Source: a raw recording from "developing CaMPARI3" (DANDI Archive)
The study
CaMPARI is a fluorescent calcium sensor that violet light converts permanently from green to red while calcium is high. It also dims reversibly on binding calcium, so it can follow activity live, with the opposite sign to GCaMP. CaMPARI1 and candidate variants were expressed in mice with viral vectors and compared.

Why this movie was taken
It is one of many recordings made to compare variants in living visual cortex. Mouse phpV7-3 (P60) expresses CaMPARI1 variant 7 after retro-orbital injection of a PHP.N-capsid virus. Two-photon imaging at 950 nm, 145 µm deep by the recording's name, during visual stimulation (type and timing not stored). Left: fluorescence, darker when calcium rises. Right: same area, fall below each pixel's 85th percentile in the clip, in noise units (black 1, white 16), so dimming looks white. 150 frames, 0-59.6 s, about 0.4 s apart, each averaging 12 raw frames; smoothed in space and time. It is a 172x172 px crop of a 512x512 field, enlarged 2-fold; crop and excerpt were chosen using the authors' traces, not at random. No scale; orientation uncertain. Motion and bleaching are uncorrected; noise, movement, bleaching, stray light or vessel shadows can also show on the right.

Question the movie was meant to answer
Does the fluorescence of this variant change during visual stimulation, and if so where, when and in which direction?

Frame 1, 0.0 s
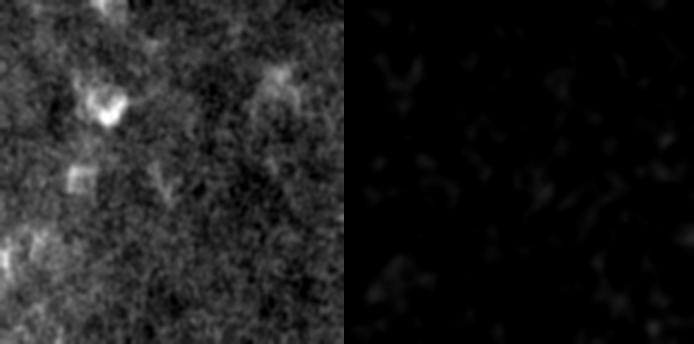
At 145 µm, this plane probably lies in upper layer 2/3 of visual cortex, where neurons receive feedforward and local input. Systemically delivered PHP.N vector has left CaMPARI1 variant 7 in a few clearly visible cells. The brightest has a cup-shaped rim around a darker centre, as expected if the sensor fills the cytoplasm and is largely kept out of the nucleus; weaker cell-like profiles lie nearby, and the diffuse glow between them probably comes from fine processes and out-of-focus cells.

When a neuron spikes, voltage-gated channels admit calcium, which binds the sensor's calmodulin; calmodulin then grips its peptide partner and the chromophore dims. Pumps and exchangers clear the calcium and the fluorescence returns. The test is whether visual drive produces such reversible dimming in this variant, and in which cells. Permanent photoconversion needs violet light and is not what is being followed here.

At the start, the cells sit close to their own bright level: the drop map is almost black, with only faint scattered patches and no strong signal matching the bright soma. That fits low, resting-like calcium, though the reference is relative to this clip, and unbleached sensor would also make early frames bright. Whether a stimulus is on is unknown.

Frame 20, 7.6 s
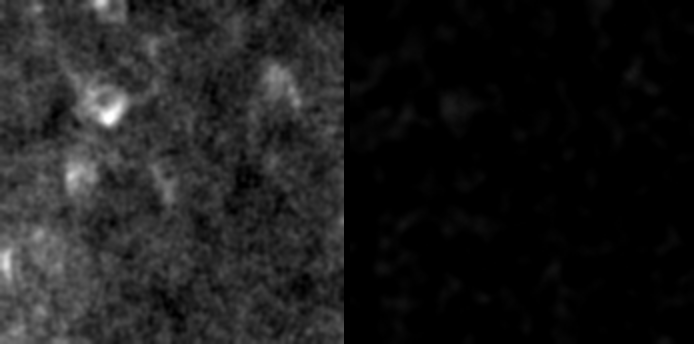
The brightest neuron stays near its resting-like level for most of this interval, then gives a first, tentative hint of a calcium rise. Through about 6.4 s the drop map shows only faint, shifting patches that follow no cell. From 6.8 s a weak patch builds over this soma and lasts through 7.6 s, at about four noise units. If real, spiking has probably begun to admit calcium and the sensor is starting to dim; whether it grows will decide.

The hint is not private to this cell. The weaker cell across the tissue dips as far near 7 s and is already recovering, a cell at the field's edge dips less, and the tissue between, full of axons and dendrites, loses about 1% of its signal. Neuropil in mouse visual cortex responds strongly to gratings and fluctuates coherently over distance (PMC5519560), so weak shared input could explain this; a small change in overall brightness could too. The smaller neuron barely changes.

The soma now shows a more complete cytoplasmic ring around its dark nucleus and thin processes, probably dendrites, leaving it, which supports a neuronal identity.

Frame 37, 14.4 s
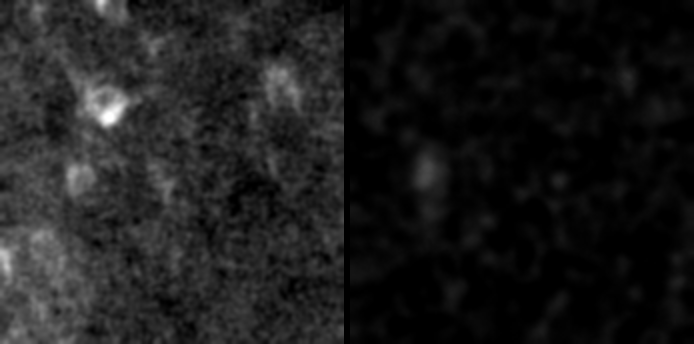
The brightest neuron appears to have gone through a calcium transient and largely recovered, and a second cell is now starting its own. After the hint near 7 s eased, the drop over this soma climbed from about 8.4 s, came close to full depth by 9.6 s, eased briefly and peaked again near 11 s at seven to eight noise units. It weakened by 12 s and was almost gone by 13.2 s, when its cytoplasmic rim was bright again. This probably reflects two bouts of spiking, or one uneven bout, that loaded the sensor with calcium, then pumps and exchangers clearing it. Recovery rules out bleaching, and the steadier neighbours make a focus shift less likely.

From about 13.6 s the smaller cell beside it dims, and by 14.4 s a drop of similar size covers its soma and trails along one side, perhaps into a process. The cells are thus active at different times, as expected if they differ in stimulus preference or fire spontaneously. Faint patches rise across the field as this drop grows, so shared activity in surrounding axons and dendrites, or slight movement, may contribute.

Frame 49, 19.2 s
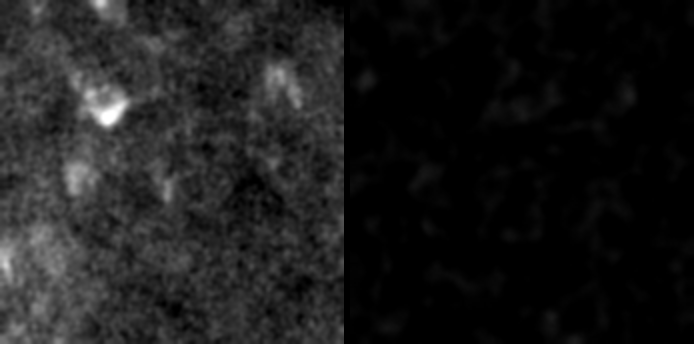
The smaller neuron completes a calcium transient of its own, so the dimming at 14.4 s was a real event and not a one-frame fluctuation. The drop stays on its soma at about eight noise units through 16 s, eases slightly by 16.8 s, deepens again near 17.6 s, and then fades to a trace by 19.2 s as the soma regains its brightness. Probably two bouts of spiking, or one uneven bout, kept calcium high for about four seconds, and clearance then freed the sensor within roughly a second and a half. A resurgence before the final fall points to renewed calcium entry, which slow release from the sensor alone would not give.

The weaker cell across the tissue dims modestly at the second peak, near 17.2-17.6 s, together with the tissue between cells, so that peak may include shared input. The brightest neuron changes little throughout, which makes movement or a change in the whole tissue an unlikely cause of the main drop. Two neighbours have now responded reversibly, one after the other, as expected if they prefer different stimuli, though spontaneous firing could look the same. The trail seen at 14.4 s did not persist steadily, weakening the idea of calcium spreading into a process.

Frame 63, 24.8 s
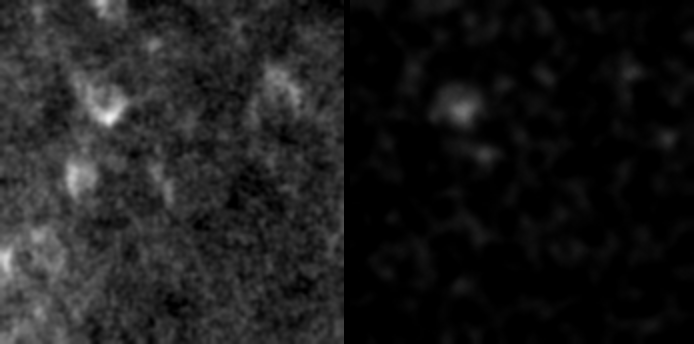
The brightest neuron is entering a second calcium rise after about ten seconds of rest. From 20 to about 23 s the local network appears quiet: the drop map is nearly empty, and this cell's cytoplasmic ring is at full brightness, so its sensor had probably returned to its mostly calcium-free state. A faint drop appears on its soma at 23.6-24.0 s. By 24.8 s it covers the cell body at nearly ten noise units, strongest over the thick part of the rim where most of the sensor lies, and the rim itself is visibly dimmer. Renewed spiking is probably letting calcium in.

The smaller neuron stays bright, which makes movement a weaker explanation. The response is not confined to one cell, though: the edge cell has dimmed slightly since 23 s and the weaker cell across the tissue follows by 24.8 s, so some input may be shared while the brightest neuron responds most. The onsets are roughly 16 s apart, which could reflect a repeated stimulus, but two events without stimulus timing cannot exclude spontaneous firing. A weaker patch nearby matches no clear cell; it may be a process or noise.

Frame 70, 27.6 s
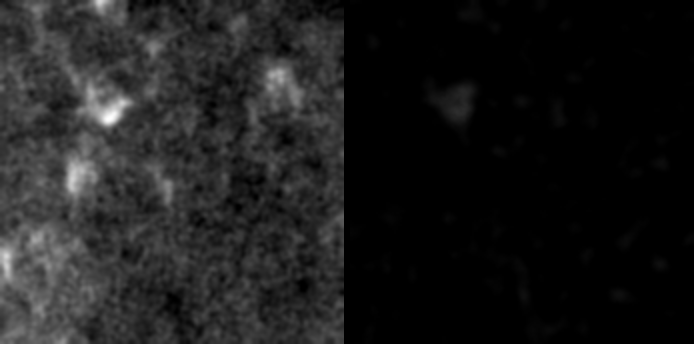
The brightest neuron goes through a full second calcium rise and is now clearing it. The drop over its soma climbs to a maximum near 25.6 s, at about fifteen noise units and close to the top of the map's range, then fades to a weak remnant by 27.6 s as the cytoplasmic rim brightens again. Spiking probably peaked and then slackened, so extrusion outpaced entry and calcium left the sensor.

This drop is about twice as deep as the first, though it took much the same time to develop, roughly two seconds from onset. The larger load therefore probably reflects more intense firing; smoothing stretches both rise and fall.

The edge cell takes part: it dims to about seven noise units near 26.0 s and recovers by 27 s, and the weaker cell across the tissue dips less, near 25.2 s. The smaller neuron shows no comparable drop, which argues against movement and suggests input reaching some cells more than others. The weak patch nearby fades by 26.4 s; it could be an active process, but remains close to noise. A stimulus trigger is still unproven.

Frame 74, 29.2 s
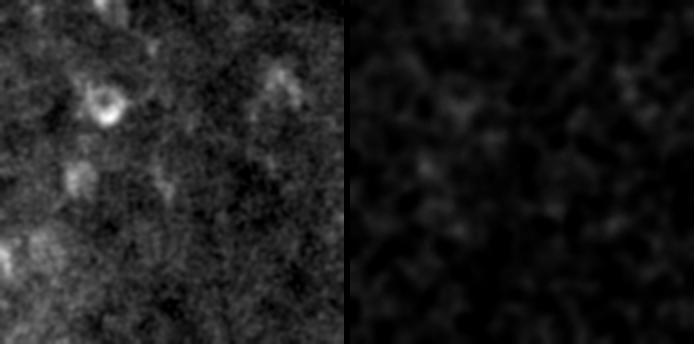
The brightest neuron nearly finishes clearing its second calcium load, and a new dimming then begins in several cells at once. The drop over its soma shrinks from 27.6 s to a trace by 28.4 s, roughly 3 s after its peak, so calcium has probably been extruded and most of its sensor has returned to the bright state.

From 28.8 s, and more clearly at 29.2 s, weak dimming spreads in patches across the whole field, over cells and the tissue between them. The smaller neuron falls fastest, to about seven noise units in 0.8 s and by more than twice as much as the tissue around it; the brightest neuron, the edge cell and the weaker cell across the tissue reach about six. The diffuse part could be shared activity in surrounding axons and dendrites, because in mouse visual cortex neuropil responds strongly to gratings and fluctuates coherently (PMC5519560).

A change in depth or in overall brightness could also dim everything together. However, the pattern of structures in the surrounding tissue is little changed, and the somata stand out from the general fall, so the start of a calcium rise is the likelier reading.

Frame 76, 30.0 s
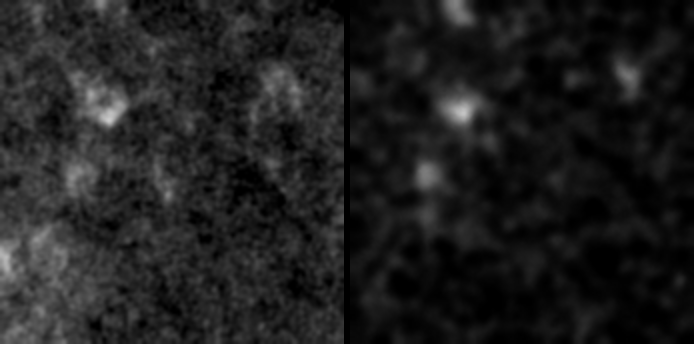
Several neurons now raise calcium together, in the strongest shared event so far. Through 29.6 and 30.0 s the drops deepen on the brightest neuron, the smaller neuron, the edge cell and the weaker cell across the tissue, and all four fade in the fluorescence. The smaller neuron and the weaker cell led: they were half dimmed at about 29.1 s, the edge cell shortly after, and the brightest neuron is still falling at 30.0 s, when its drop is the largest though below its peak near 25.6 s.

The tissue between cells has also dimmed, by nearly 3%, its deepest fall so far and slightly ahead of the somata. That order fits input arriving first in axons and dendrites and then driving cells to spike, though smoothing and mixed light limit what a few tenths of a second can show.

A visual stimulus or a spontaneous change in network state could supply such input; stimulus timing is unknown. A depth or brightness change could dim everything together, but the somata fall much more than the tissue, at different rates, and the bright cell at the opposite edge falls little more than its surroundings.

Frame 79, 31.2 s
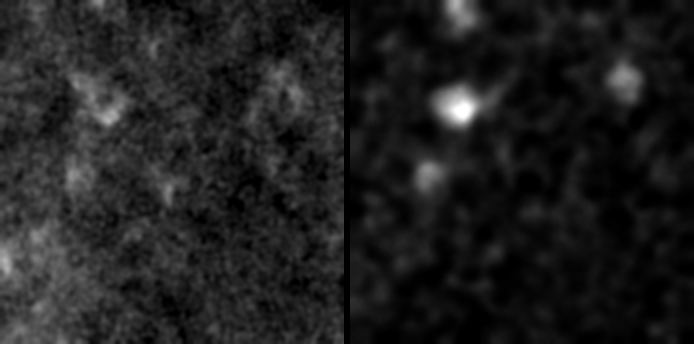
The shared calcium rise is deepening, but the cells differ in how far they go. The brightest neuron's drop reaches the top of the map's range over the thick side of its rim by about 31 s, while the rim itself keeps fading in the fluorescence through 31.2 s. Spiking is probably sustained, with calcium entering faster than pumps remove it. The smaller neuron holds roughly level at ten to eleven noise units, the edge cell deepens to nearly thirteen, and the weaker cell across the tissue dims more and over more of its body.

The tissue between cells stays at its dimmest, so the background input is probably continuing as well. Different depths and courses in neighbouring cells make a single depth shift an unlikely main cause.

A thin drop also joins the brightest soma by 30.8 s and sharpens by 31.2 s, probably a dendrite. In other cortical neurons, backpropagating spikes open dendritic calcium channels within milliseconds, so its gradual appearance more likely reflects accumulating signal than spreading calcium. Slight movement could still contribute.

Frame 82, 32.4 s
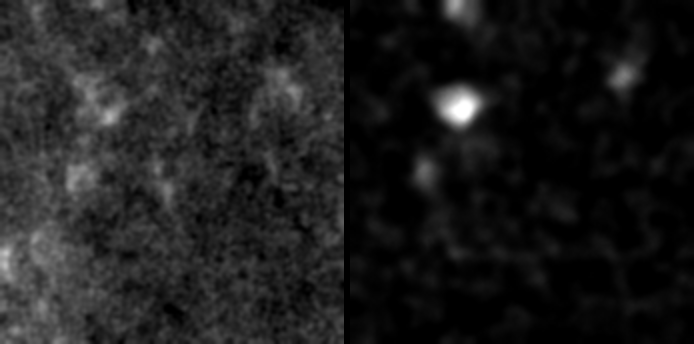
The shared event reaches its turning point, and the cells begin to clear calcium within about a second of each other. The brightest neuron's rim is at its dimmest at 31.6-32.0 s and has started to brighten by 32.4 s, even though the drop map still sits at the top of its range and hides the change. Spiking has therefore probably begun to slacken already; a long plateau of firing is not needed. The smaller neuron, the edge cell and the weaker cell across the tissue turn slightly earlier, their drops levelling off at about 31.2-31.6 s and shrinking by 32.4 s, as the tissue between them also starts to recover.

Such near-joint recovery is what a common input ending would produce, with the most heavily loaded cell turning last. By itself it does not exclude a field-wide artefact; the very unequal depths of the drops are better evidence for calcium.

The probable dendrite loses its drop ahead of the soma, shortening at 31.6 s and almost gone by 32.4 s. Thin dendrites in other neurons clear calcium faster because they have more membrane per volume; however, its signal was weak, and slight movement could also have removed it.

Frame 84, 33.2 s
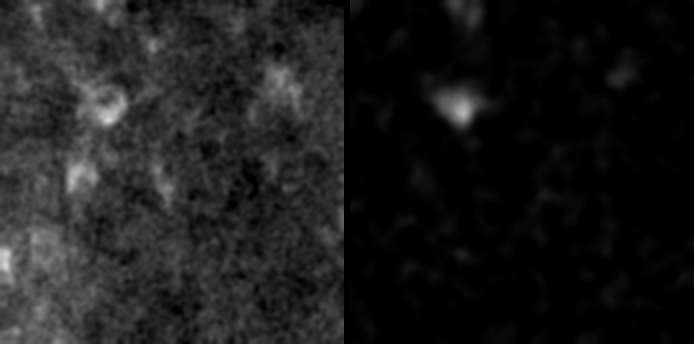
The brightest neuron is now clearly clearing its calcium load, and the shared event is ending. Its cytoplasmic rim, brightening since 32.4 s, has won back nearly half of its loss by 33.2 s and again stands out around the dark nucleus, while its drop comes off the top of the map's range to about thirteen noise units. Spiking has probably slackened, so pumps and exchangers outpace entry and calcium leaves the sensor. Half-recovery within about 1.3 s of the deepest point shows that slow release from the sensor did not hold this cell dim for long.

The other cells recover on nearly the same schedule: the smaller neuron and the weaker cell across the tissue are more than halfway back, and the edge cell about halfway. The brightest neuron looks last mainly because its drop was the largest, so more of it remains to be seen; its true lag is only a few tenths of a second. That near-synchrony fits a common input switching off. Faint tapers still flank its soma, perhaps the bases of dendrites, but they are too weak to compare clearance rates.

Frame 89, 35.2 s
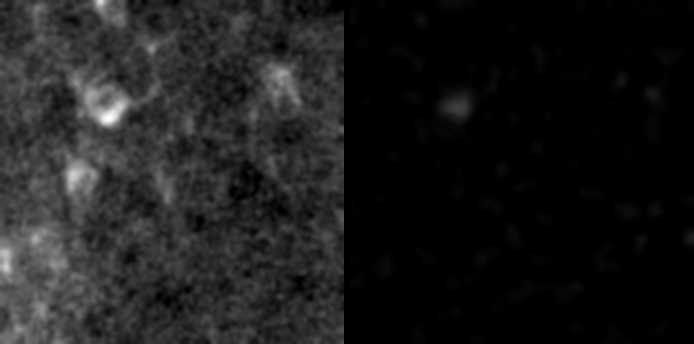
The brightest neuron clears most of its remaining calcium quickly, then stalls short of full recovery. Its drop falls to about eight noise units by 34.0 s and changes little to 34.8 s, easing slightly by 35.2 s, and its cytoplasmic rim holds at a level where roughly a quarter of its largest loss is still missing. Most spiking has probably stopped, but sparse firing or slow release from the sensor could keep some calcium bound.

The remnant spans the soma, with its strongest part now at the dark, nucleus-like centre and inner rim and less over the thick rim. The centre retains a somewhat larger share of its peak drop than the rim does, as late nuclear clearance would give. In hippocampal neurons, however, calcium crossed the nuclear envelope freely and the two compartments decayed alike (PMC1950097), and out-of-focus cytoplasm or a small depth change could also explain the difference.

The other three cells have recovered by 34.0 s, ending the shared event. A thin process, probably a dendrite, is again visible beside the brightest soma, as expected from recovered sensor or a shifted focus.

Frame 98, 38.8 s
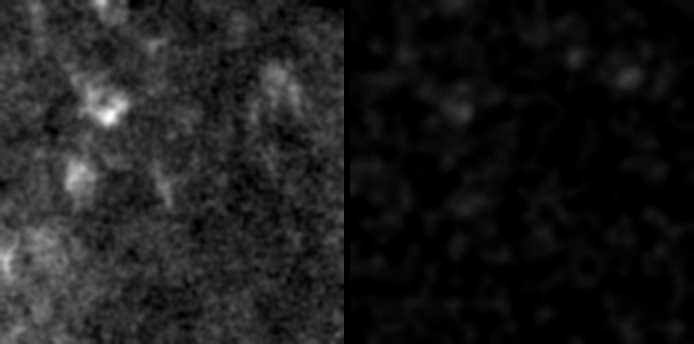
The local network returns to a calcium-free-like rest for about two seconds, then several cells start to dim together again. The brightest neuron has only a trace of its last remnant by 36.0 s, and at 37.2-37.6 s its rim is at full brightness while the drop map is almost empty. Extrusion has probably emptied the cytoplasm, and this full return after its largest load shows that the sensor is not held dim and that bleaching contributes little.

From 38.4 s dimming spreads across the field, and by 38.8 s it stands out over the brightest soma and the weaker cell across the tissue at about seven noise units, with the edge cell at about five; the smaller neuron does not join. The tissue between cells dips too, by nearly 2%. Renewed common input that reaches some cells more than others is the simplest reading. A depth or brightness change could add to the diffuse part, but the pattern of surrounding structures stays much the same and the smaller neuron keeps its brightness.

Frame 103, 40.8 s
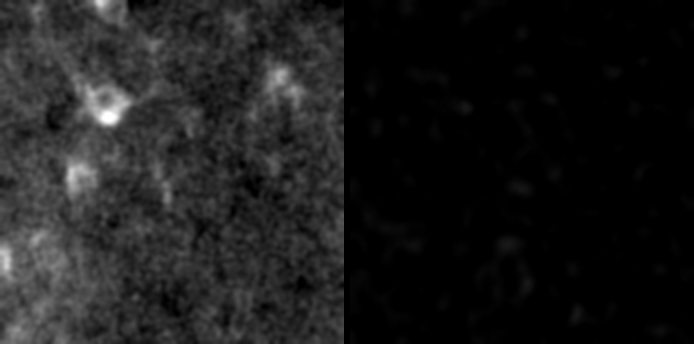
The renewed activity stays modest, and the cells return to a calcium-free-like rest. The drop on the brightest neuron peaks near 39.2-39.6 s at almost eight noise units, about as deep as its first transient near 11 s and about half its event near 25.6 s, then shrinks to almost nothing by 40.8 s. Its rim dims and recovers with it, so a further bout of spiking probably added a small calcium load that was cleared within about two seconds.

The weaker cell across the tissue and the edge cell take part but recover sooner, mostly by 40.0-40.4 s, along with the tissue between cells; the smaller neuron never joins. A brief common input to a subset of cells fits this better than a depth shift, which should have dimmed the smaller neuron as well. The last trace on the brightest neuron is a spot on the process side of its soma, close to noise.

The thick rim is now very bright, so the sensor there is probably almost calcium-free and little bleached.

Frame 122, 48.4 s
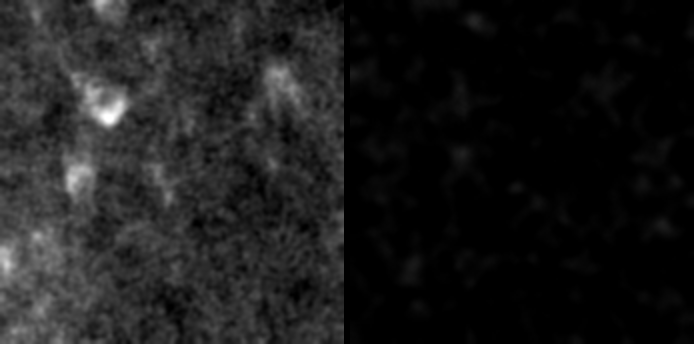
The smaller neuron fires off a calcium transient of its own while the rest of the visible network stays quiet. Its soma is bright at 40.8 s, starts to dim just after 41 s, is deepest near 42.4 s at about ten noise units, close to its level in the shared event, and is bright again by 44.8 s. Spiking probably let calcium in for a second or two, and extrusion then freed the sensor within about two and a half seconds of the peak.

The brightest neuron keeps its full rim throughout this event, so movement is an unlikely cause. A faint tail below the dimmed soma may be a proximal process, but it is close to noise.

From 44.8 to 46.0 s the map is almost empty and the brightest, edge and weaker cells and the tissue between them are at or near their brightest. A small, partly shared dip follows at 46.4-47.2 s: the brightest neuron, the edge cell and the weaker cell each drop by about five noise units with the tissue, while the smaller neuron does not. Weak common input or a slight brightness change could cause it. By 48.4 s only faint patches remain.

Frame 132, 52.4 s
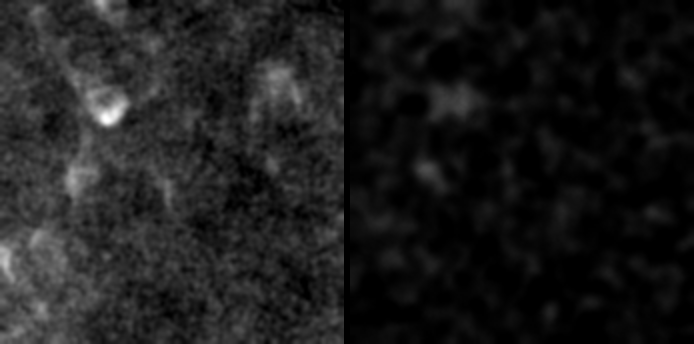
The network stays near rest for most of this interval, with one weak dip, and the smaller, brightest and edge cells then dim nearly together as a further shared calcium rise may be starting. The brightest neuron carries a drop of about six noise units at 49.2-50.4 s, nearly as deep as its first transient, and has mostly lost it by 51.2 s; the weaker cell and the edge cell dip slightly with it. At 51.2 s a cytoplasmic ring with thin processes on both sides, probably dendrites, shows mostly calcium-free sensor in good focus.

The smaller neuron dims first, from 51.6 s, and peaks by 52.0 s. By 52.4 s it and the brightest neuron carry drops of seven to eight noise units and the edge cell six, so common input could be making all three spike.

A slight depth shift could contribute. The brightest neuron's drop lies across its upper soma and the bases of its processes, sparing the thick rim where its clear transients were strongest, the smaller soma changes shape, and weak dimming spreads between cells. Growth over the thick rim would favour calcium.

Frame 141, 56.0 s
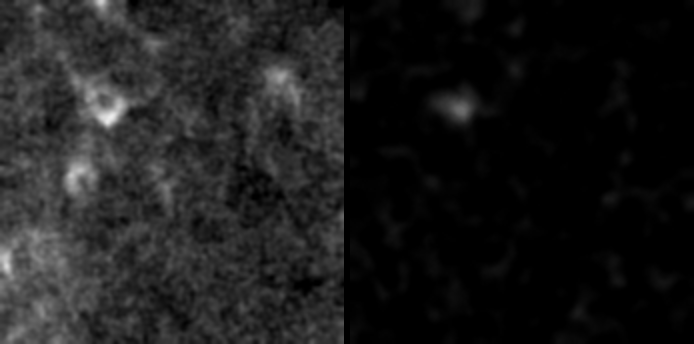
The brightest neuron carries out another clear calcium transient and is now clearing it. Its drop, tentative at 52.4 s, gathers over the soma, reaches the thick rim by 53.2 s at ten to eleven noise units, and deepens slightly to nearly twelve at 55.2 s while the rim dims. This plateau is not clipped, so continued spiking probably balanced extrusion for about two seconds, though temporal smoothing and slow calcium release could prolong it. Growth over the rim favours calcium over a depth shift. By 56.0 s the drop is smaller and the rim brighter, as pumps and exchangers gain on entry; the remaining loss is still larger over the rim than at the nucleus-like centre, so there is no sign here of late nuclear clearance.

Other cells join in their own ways. The edge cell dims to almost nine noise units near 53.2-53.6 s, more than half its shared-event drop, and is largely back by 56.0 s. The smaller neuron recovers by 53.6 s, then dips weakly again near 55 s, and the weaker cell across the tissue dips near 54.6 s. Some input is probably shared, with different timing or strength in each cell.

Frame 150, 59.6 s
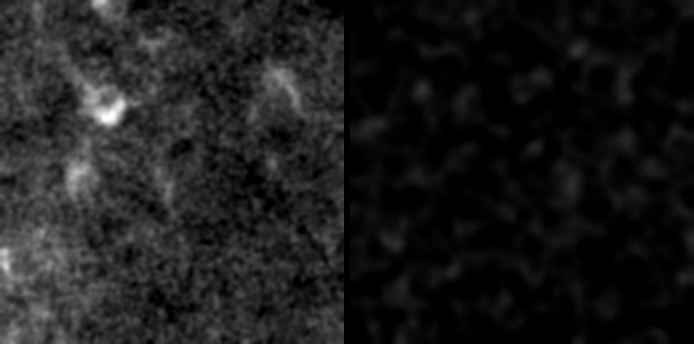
The brightest neuron finishes clearing its calcium and returns to rest. Its drop shrinks to a small spot by 56.8 s and is nearly gone by 57.6 s, while the thick rim regains nearly its full brightness. Rim and centre lose their drops at about the same pace, as expected if calcium equilibrates freely between cytoplasm and nucleus.

From 58.4 s, weak dimming spreads over cells and the tissue between them without concentrating on any soma. Bleaching is an unlikely cause, because the tissue dips within about a second and its slow downward trend across the whole clip is under 1%. Weak shared activity in axons and dendrites, slight movement or a brightness change could all produce it.

Over the clip, variant 7 dims and recovers in individual neurons. The brightest neuron does so clearly five times, and the edge cell often follows it, while the smaller neuron is mostly active at other times. That fits calcium rising with spiking, but without stimulus timing, visually driven and spontaneous activity cannot be separated.

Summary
Neurons in visual cortex admit calcium when they spike. Calcium binding dims CaMPARI1 variant 7, and clearance lets it brighten again. At rest, the sensor fills the cytoplasmic ring around a darker nucleus, seen well at 40.8 s. The brightest neuron dimmed and recovered clearly five times: near 9-11 s, 25.6 s, 32 s (the deepest), 39 s and 53-55 s, with a weaker dip near 50 s. Its smaller neighbour dimmed mostly at other times, at 14-18 s and near 42 s. At about 29-33 s four cells dimmed together; the smaller and weaker cells fell first, the brightest last and furthest, and all recovered within a few tenths of a second of each other. Smaller events also involved more than one cell: the edge cell joined the brightest neuron near 26, 39 and 53 s, and the weaker cell joined near 25 and 39 s. This suggests common input that reaches cells unequally; spiking was not measured. The tissue between cells dimmed by 1-3% in several of these events, probably as axons and dendrites took part, since neuropil in mouse visual cortex responds strongly to gratings and fluctuates coherently (PMC5519560). Sideways movement was negligible and bleaching very small; slight depth or brightness changes remain possible.

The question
The movie answers partly. Variant 7's fluorescence does change: it falls and recovers within seconds, the direction expected for rising calcium. The map can show only falls, so the evidence for direction is the soma itself, faded at 32.0 s and bright again at 40.8 s. Changes centre on individual somata: the brightest neuron, the smaller neuron (14-18, 29-33, 42 s), the edge cell (26, 31, 53 s) and the weaker cell across the tissue (31, 39 s). Different depths and partners argue against bleaching or movement as the main cause. Visual drive is not proven. Field-wide dips often begin roughly 8 s apart, near 6, 14, 22, 38 and 46 s, but this rhythm is not significant here on its own. It is clearer in two sister recordings, including one from this mouse, and an 8 s cycle would fit a published CaMPARI protocol of 4 s gratings followed by 4 or 8 s of gray (PMC9871923). The largest event does not clearly keep to it. A clip selected for activity cannot show how common responses are.

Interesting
1. The brightest neuron and the edge cell tend to dim together even outside the large event (correlation 0.77 after removing the surrounding signal), whereas the brightest and the smaller neuron do not (-0.19). Shared tuning or local coupling could link the first pair. I am moderately sure of the pairing, unsure of its cause, and the edge cell is cut by the crop. Repeat with logged stimuli, pupil measurements and motion correction.

2. After the largest event the brightest neuron stalled short of recovery (34-35.2 s), and its nucleus-like centre kept a larger share of its drop than the rim did. After the 53-55 s event the two recovered alike, and in hippocampal neurons calcium crosses the nuclear envelope freely (PMC1950097), so late nuclear clearance is doubtful; sparse firing or out-of-focus cytoplasm may explain the stall. Confidence is low. Fast volumetric imaging with separate nuclear and cytoplasmic sensors would test it.

3. The bright cell at the opposite edge dims little more than its surroundings, even when four others respond. It could be untuned to the stimulus, a different cell type, or unhealthy with unresponsive sensor. I am moderately sure that any response is small, but not of the reason; the clip is short and the cell is cut off by the crop. Longer recordings with varied stimuli, then cell-type staining or electrically evoked spikes, would distinguish these.

